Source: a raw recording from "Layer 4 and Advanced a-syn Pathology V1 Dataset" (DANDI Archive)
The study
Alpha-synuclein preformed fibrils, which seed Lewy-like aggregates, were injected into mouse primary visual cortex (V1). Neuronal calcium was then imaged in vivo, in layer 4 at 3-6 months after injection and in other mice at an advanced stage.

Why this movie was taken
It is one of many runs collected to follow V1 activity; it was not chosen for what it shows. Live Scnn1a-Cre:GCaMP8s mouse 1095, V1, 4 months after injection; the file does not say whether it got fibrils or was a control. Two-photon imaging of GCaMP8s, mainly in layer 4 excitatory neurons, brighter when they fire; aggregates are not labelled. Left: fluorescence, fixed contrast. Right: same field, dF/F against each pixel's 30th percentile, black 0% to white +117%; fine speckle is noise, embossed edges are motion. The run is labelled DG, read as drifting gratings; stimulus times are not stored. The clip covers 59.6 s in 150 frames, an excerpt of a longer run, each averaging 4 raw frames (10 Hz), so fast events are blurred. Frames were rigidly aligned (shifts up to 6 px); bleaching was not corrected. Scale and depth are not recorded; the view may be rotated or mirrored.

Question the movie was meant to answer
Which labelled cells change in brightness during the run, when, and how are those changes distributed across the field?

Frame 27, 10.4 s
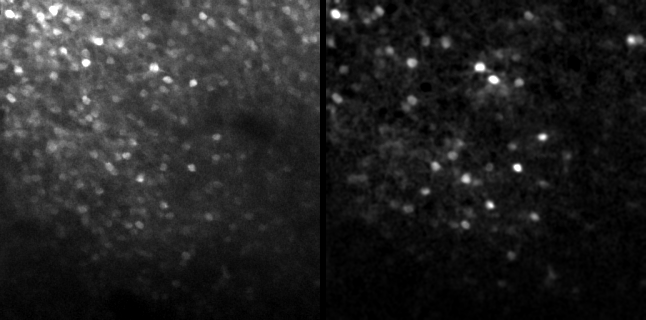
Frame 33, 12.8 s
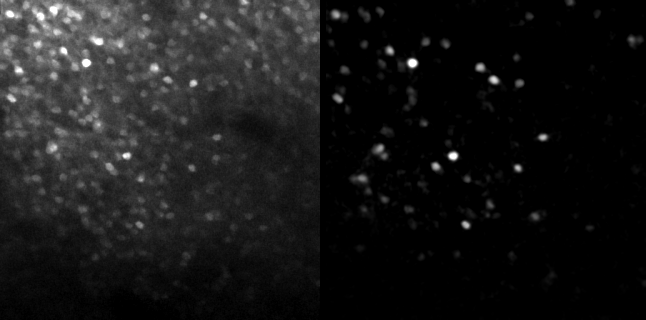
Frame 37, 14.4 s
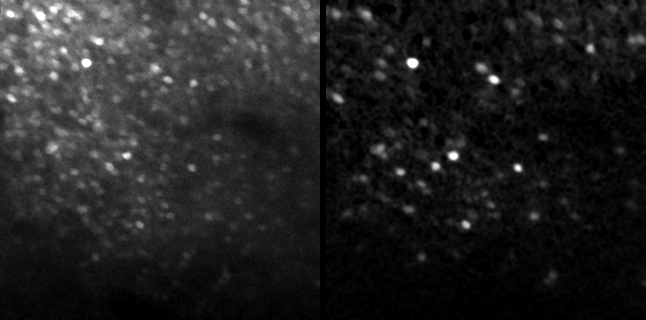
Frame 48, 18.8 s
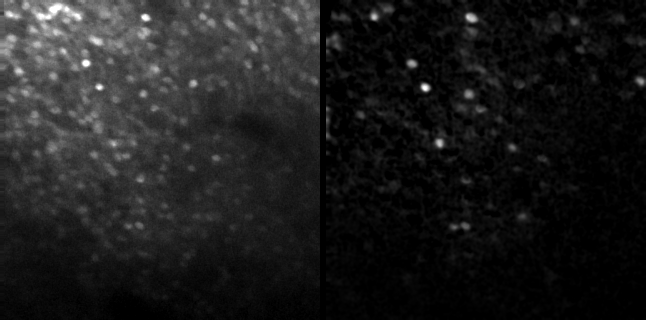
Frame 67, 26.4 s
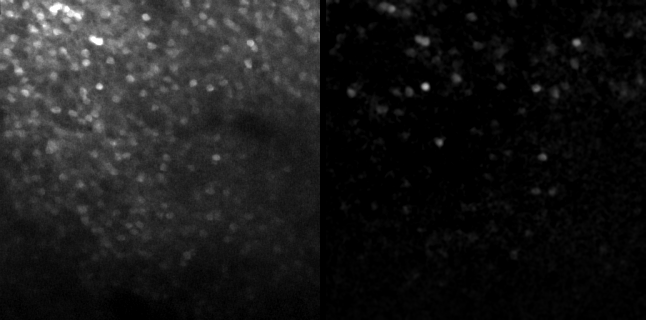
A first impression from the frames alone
The broad 10-15 s group later reappears as two separate subsets. At 11.6-15.2 s these four somata are active together. At 32-36 s the field-edge soma and the dense-region soma near the dim region return, without the other two. At 57.6-59.6 s the 14.4 s leader and the soma bordering the dim region return, without the first two. The summary notes only the second pairing. Inference: the early event may have merged two ensembles with different tuning, perhaps because arousal after the movement at 8.4 s lowered the threshold for recruitment. Chance overlap is possible with so few episodes.

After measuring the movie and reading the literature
Same four neurons re-pair; no group-level split
Four visual-cortex neurons active together early in the movie really do come back later as two different pairs, but 27 of the 45 early cells return in neither later episode and random shuffles give such a re-pairing in about two-thirds of trials, so it is not evidence that two groups had merged.

What fails first: the group-level claim. Of 45 cells in the early event, 27 return in neither later window, 12 only in the middle, 5 only at the end and 1 in both, and most later cells are new (24 of 37; 13 of 19). The decisive test, grouping activity by grating direction and running over the whole run, cannot be done: none of these is stored.

What is seen is the four-cell pattern, 4 of 4. After converting the left panel to linear brightness and subtracting neuropil, all four somata rise at 9-16 s; B and C rise again from about 31 s while A stays flat and D nearly so; A and D rise again from 57.4 s while B and C stay low. The bodies are in place. It is less tidy than described: A was active at the start, B rises alone at 50-52 s, and D shows small bumps. A few neighbours share some rises.

Chance gives such a re-pairing easily: random time shifts produce at least two exclusive returners on each side in 66% of trials. Population patterns of the three episodes are nearly unrelated, although parts of one episode correlate at 0.59-0.71. Middle and late return look independent, but at the main threshold that test could not have detected even a perfect split; only at the loosest threshold (7 in both, 8.75 expected, 76 cells) is a complete split excluded. Strong early cells are reused more than expected, and late returners are slightly above shuffles (P=0.06).

My explanation, about 60%, is sparse cell-specific responses to successive differing inputs. Onsets follow a 4-s rhythm (p=0.002) that holds in both cell halves and without blurred frames. I infer a grating cycle. Against this, the rhythm is significant in 1 of 5 grating movies, image sharpness shares the period, and B and C's middle onsets do not match A and D's phase. The excerpt cuts the last episode to 2.4 s, and frame averaging could alias a faster rhythm.

Arousal is untested. Blur precedes both A/D onsets, but blur at 19-20 s, deeper than at 8.4 s, was followed by few onsets.

None of 5 other movies exceeds its shuffles for such splits, though repeat co-onset pairs are above chance in this mouse's other run. The record says nothing on this, and no paper was found. Recurring V1 ensembles sharing some neurons are already described in layer 2/3 (PMC8376248). Fibril status is unknown, so nothing here bears on pathology.

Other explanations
1. Chance overlap of slow, independent transients: 15% as the whole account. For: 66% of shuffles. Against: shared 4-s rhythm and over-representation of strong cells.
2. Two tuned ensembles merged early (the first reader's): 10%. For: A and D share onset frames twice; rise vectors of the 9.2 and 57.2 s slots correlate at 0.3, among the higher slot pairs, the highest being 0.4; late returners slightly above null (P=0.06). Against: 27 of 45 return in neither; later events mostly new cells; no exclusivity where testable; B and C return 1.2 s apart.
3. Movement or arousal recruits A and D, or lowered the threshold early: 12%. For: blur precedes both A/D onsets and the broadest event; sharpness shares the 4-s rhythm. Against: deeper blur at 19-20 s than at 8.4 s is followed by 3 onsets in each of two 4-s bins, vs 25 in the bin after 8.4 s; no A/D onset at 41.2 or 54 s. Not testable without behaviour.
4. Focus shift, neuropil or display artefact: 3%. For: blur just before A/D; a few neighbours co-rise. Against: bodies in place, frames sharp in the last episode (0.96-1.10), 6.7% of ROIs rise >0.3 at the end.
Processing: no projection. Averaging 4 raw frames blurs onsets to 0.4 s and could alias a faster rhythm to 4 s. The excerpt (600 of 1500 raw frames) cuts the late window to 2.4 s, lowering late counts. Neither could create the four bodies' reappearance; both limit the group test.

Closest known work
Nearest, opened: PMC8376248 (Long-term stability of cortical ensembles). Same: recurring co-active groups in awake mouse V1 under gratings; about 50% of neurons belong to one stable ensemble, under 20% to more than one, the rest to none; shuffle controls. Differs: layer 2/3, weeks of tracking, one grating direction, no fibrils; the passages I read do not describe one broad event splitting into two. What is left as new here: only four named cells re-pairing once in one clip, at chance level.
Opened: PMC6971207, layer 4 Scnn1a-Cre GCaMP6f under 8 pseudo-random grating directions; one-photon, familiarity question, no ensembles in the passages read. PMC8643497, striatal fibrils, layer 2/3 somatosensory cortex, more activity and synchrony; other area and question.
Not opened, abstracts only: PMC11015011 (stimulus-specific onsembles and offsembles); PMC5030095 (locomotion in V1 layers 2/3 and 4).

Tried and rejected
- Drift, focus or neuropil as cause of the four traces: bodies in place, frames sharp; most but not all neighbours flat.
- Fixed stimulus sequence repeating in the clip: mean population similarity is negative at all lags from 8 to 54 s and 0.18 only at the 56-s edge.
- Exclusive sets among early cells: p 0.32-1.0 at 16 settings, but powerless at the main and strict thresholds; only the loose setting counts as a real negative.
- Equal 2.4-s windows, to be fair to the cut late episode: 4-9 early cells are active in a middle window, 6 in the late one, 0-1 in both.
- '2+2 split' scan: insensitive in the main movie, where data and shuffles both sit near 1.
- Rhythm as pure movement: survives removal of blurred frames (p=0.014), but sharpness has the same period, so not fully rejected.

